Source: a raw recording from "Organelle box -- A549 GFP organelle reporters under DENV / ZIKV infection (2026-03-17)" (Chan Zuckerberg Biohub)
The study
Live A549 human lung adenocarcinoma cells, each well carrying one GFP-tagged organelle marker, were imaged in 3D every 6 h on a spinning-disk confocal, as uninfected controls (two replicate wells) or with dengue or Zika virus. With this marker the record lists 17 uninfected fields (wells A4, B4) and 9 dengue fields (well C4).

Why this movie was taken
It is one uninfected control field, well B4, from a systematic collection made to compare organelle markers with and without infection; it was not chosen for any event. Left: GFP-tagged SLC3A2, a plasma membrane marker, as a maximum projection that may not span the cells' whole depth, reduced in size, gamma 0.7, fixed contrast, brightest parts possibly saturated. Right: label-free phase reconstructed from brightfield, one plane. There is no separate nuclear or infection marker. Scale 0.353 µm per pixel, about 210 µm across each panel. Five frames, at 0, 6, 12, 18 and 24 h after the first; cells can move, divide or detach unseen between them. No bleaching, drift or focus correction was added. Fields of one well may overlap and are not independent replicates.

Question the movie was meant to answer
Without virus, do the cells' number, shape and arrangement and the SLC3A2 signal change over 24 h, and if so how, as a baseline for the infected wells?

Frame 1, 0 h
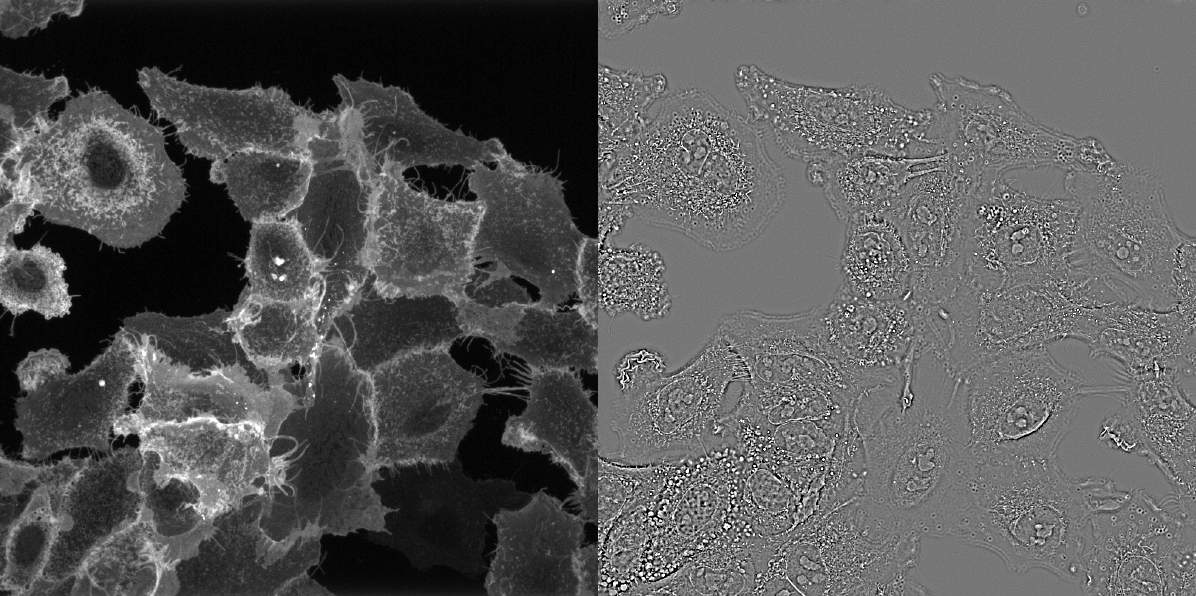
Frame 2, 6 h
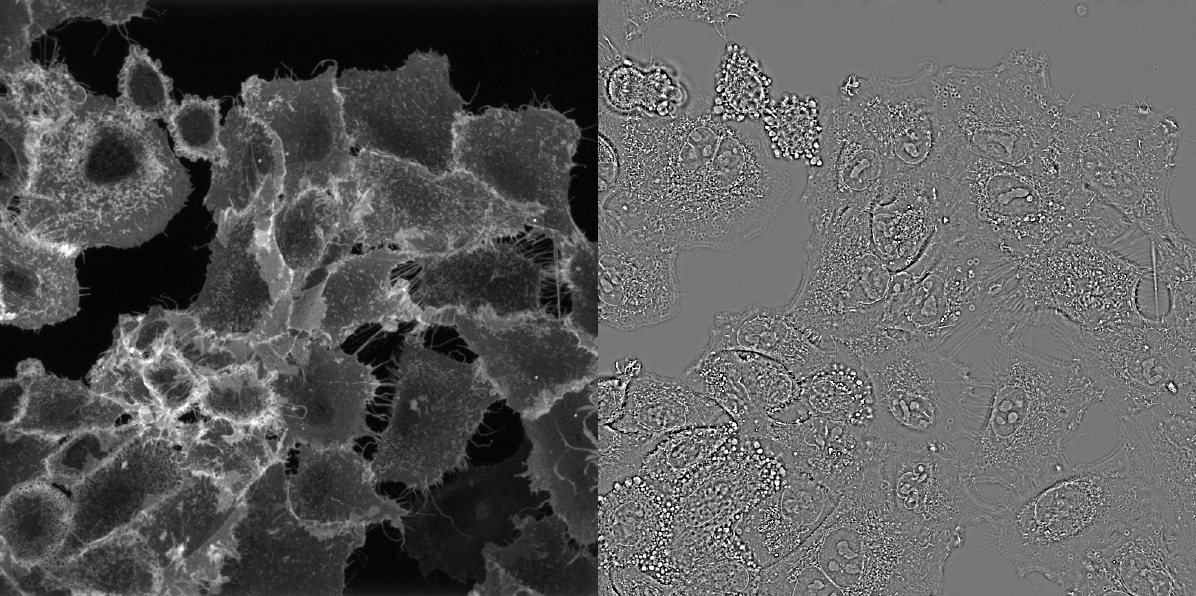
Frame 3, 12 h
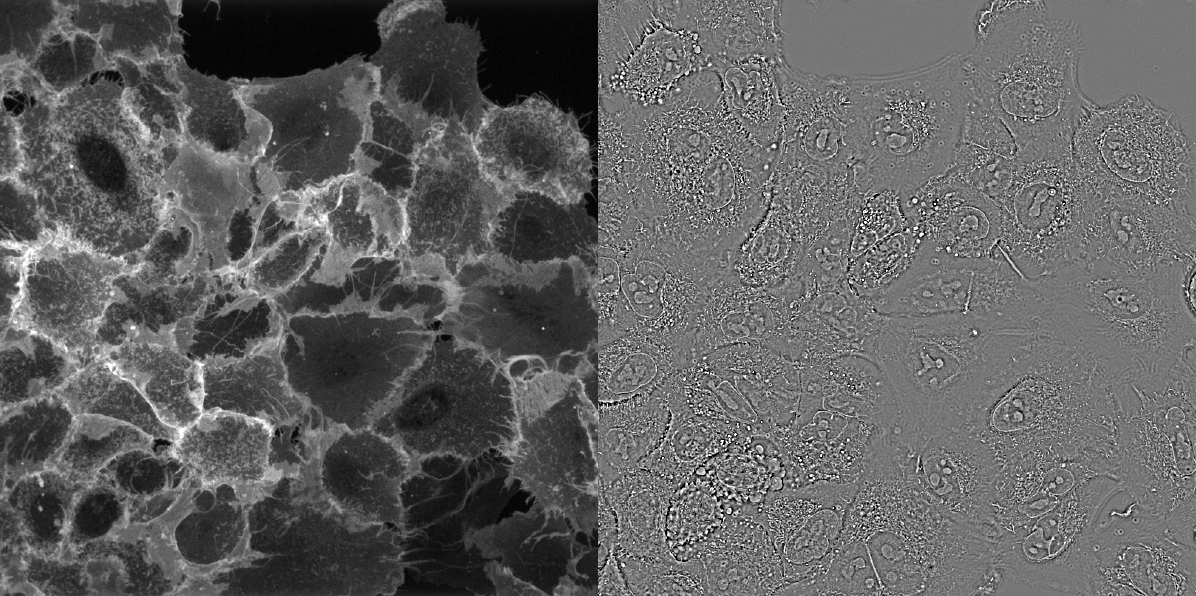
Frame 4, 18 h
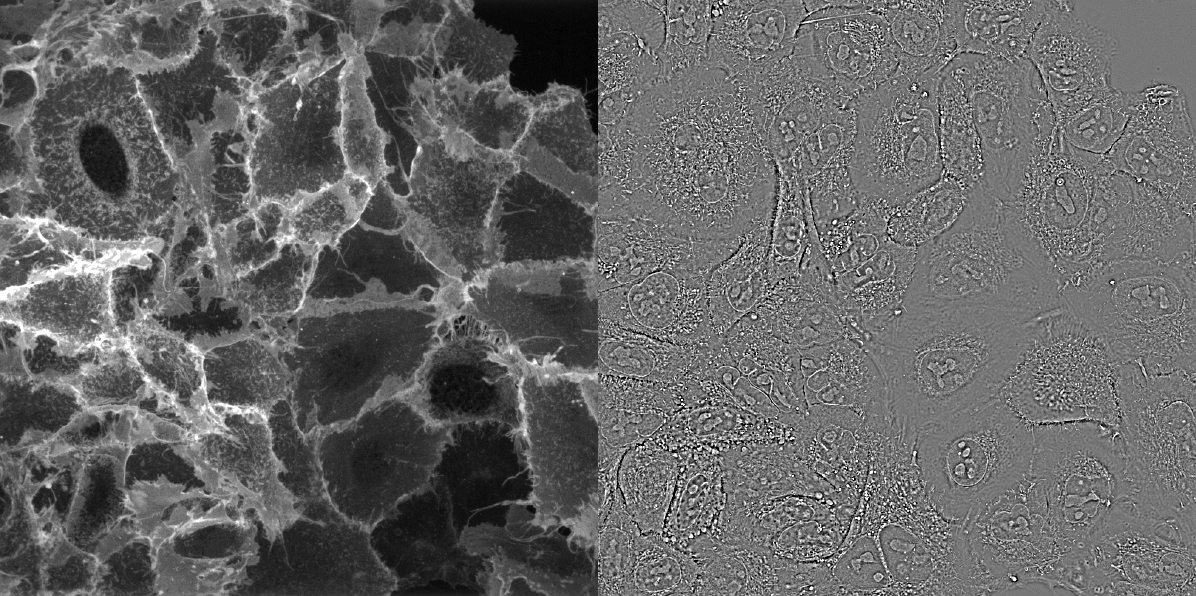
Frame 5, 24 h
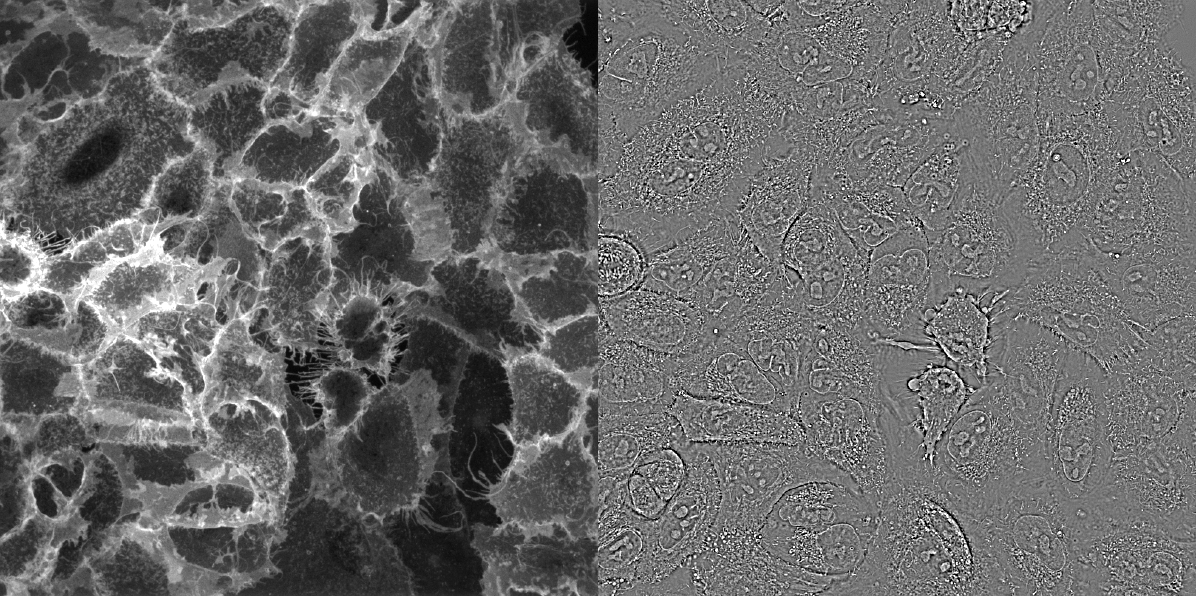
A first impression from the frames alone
Surface projections move from a dense central patch to the whole upper surface when the free lamella is lost. At 0 and 6 h short SLC3A2-lined projections crowd around the nuclei and stop abruptly, leaving a broad smooth rim at the free edge. By 12 h neighbours touch the cell on all sides. The projections then reach almost to its borders, look sparser and more elongated, and stay that way to 24 h. The elongated cell just to the right at 0 h also has a free edge but carries projections nearly up to it, so a free edge alone does not exclude them; broad, active spreading may. A roughly fixed set of folds could be redistributed as lamellar actin disassembles, or new folds could store spare membrane. The abrupt inner boundary suggests two distinct cortical domains, although a flat lamella whose upper surface has few folds is the simpler description.

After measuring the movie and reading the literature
Cell-surface projections spread over a once-smooth rim
In one large two-nucleus lung cancer cell, tiny surface projections first crowded around its middle and later reached almost to its border as neighbours closed in, but five snapshots of one cell cannot show whether the neighbours caused it.

The cause cannot be tested here: there is no actin or ezrin label, no height, and six hours between frames. What can be checked is the pattern, in one cell.

A large A549 cell with two nuclei sits at the edge of an uninfected colony. At 0 h SLC3A2-lined projections crowd around its nuclei and much of the side facing empty space is nearly bare. By 12 h neighbours surround most of it and projections reach near the border.

The change is real in the pixels of this cell. In the formerly free sector, density 2-6 µm inside the border was 0.09 per µm at 0 h, 0.17 at 6 h, then 0.42, 0.37 and 0.28. Moving the band inward, masking bright overlap, or dimming the 0 h frame with noise does not remove the rise, though its size is only 2-4 fold. Footprint stayed at 2075-2234 µm². Focus-sensitive detail was steady.

Several details weaken. The inner boundary is a gradient over about 8 µm. The top side was not fully bare at 0 h (0.20), and the other sides did not change. Detected projections did not become fewer, though crowding hides some at 0 h. The dark hole over the nuclei suggests that the maximum projection misses the top of the cell. Doming could thus exaggerate the crowding, and dim overlap by neighbours could add some ridges later; neither readily explains a bare rim at 0 h.

Is contact the cause? The largest step, between 6 and 12 h, coincides with it, and a smoother strip lay beside the last gap. Yet a modest rise was present at 6 h with much of the edge free. Elsewhere, 1 of 3 cells measured repeated the rise: a cell in a dengue field went from 0.11 to 0.27 while its edge stayed free. A second cell there, which I first counted by eye, did not (0.27 to 0.21), and a large two-nucleus uninfected cell that became surrounded ended sparse everywhere (0.08-0.09, near noise). Across six fields, free edges with dense projections inside were smooth over only 0-13 percent of their extent, so a free edge rarely excludes projections. My preference, at about 55 percent, is that the cell lost a thin spreading lamella, which normally carries few projections and few granules; the 0 h rim was granule-poor in phase.

No paper accompanies the record. Apical microvilli with marginal lamellipodia appear in PMC4480729, and microvilli as reserve membrane for spreading is an old idea cited in PMC7156592. What remains is a live single-cell example, not a rule.

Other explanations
(1) Contact with neighbours triggers the spread: about 20 percent. For: the main step in this cell comes with contact (lower side 0.14 to 0.36 between 6 and 12 h), and a smoother strip lies beside the last gap. Against: some rise before full contact; the DENV_1 lower cell rose at a free edge; the surrounded cell in uninfected2_1 ended at 0.08-0.09 everywhere. (2) Geometry and projection: a domed body makes projections on slopes look crowded, and flattening spreads them: about 15 percent as main cause, and it can coexist with the first. For: dark nuclear hole, centre less bright later. Against: a low rim is the part best covered by the imaged depth, and it was bare at 0 h. (3) Neighbours' lamellae or filopodia over or under the rim: about 7 percent. Masking bright overlap leaves the rise, but dim overlap cannot be excluded. (4) Noise, focus, display or outline error: about 3 percent; checks argue against. (5) Two fixed cortical domains: not needed, since the boundary is graded and disappears.

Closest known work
Nearest opened: PMC4480729, scanning electron and CD9 imaging of breast cancer cells; MDA cells have microvillus-like structures over the apex and marginal lamellipodia. Same: apical projections with a spread margin. Differs: other cells, no following of one cell as neighbours close in. PMC7156592 (opened) cites Erickson and Trinkaus 1976, 'Microvilli and blebs as sources of reserve surface membrane during cell spreading'. Same: microvilli as membrane traded against spreading. Differs: the paper studies Dictyostelium division and found unfolding unnecessary; I did not open the 1976 paper. PMC5054848 (opened): microvilli on confluent MDCK cells by atomic force microscopy; no free-edge comparison in the passages read. PMC8668114 (opened): polarity, ezrin and microvilli in epithelial cells; not about lamellae in the passages read. Abstracts only: PMC5636814, PMC5400502. What is left as new is the live example in one A549 cell, not the relation.

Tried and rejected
My first reading by eye that two DENV_1 cells repeat the spread is withdrawn for the upper cell: its rim was not smooth at 0 h (0.27) and fell to 0.21 at 6 h. First free-edge survey: rejected, because synthetic noise gives the simple detector 0.1-0.6 per µm in dim cells. Second survey: rejected, too few pixels passed. Noise-scaled survey: kept; it marks part of this cell's 0 h rim as smooth. Rises quoted from the older detector (for example the 6 h lower left, 0.42) are not used for timing, since that area was not tracked from 0 h. Segment length as elongation: rejected. Ten literature searches in open papers only; older scanning-electron work is poorly covered.

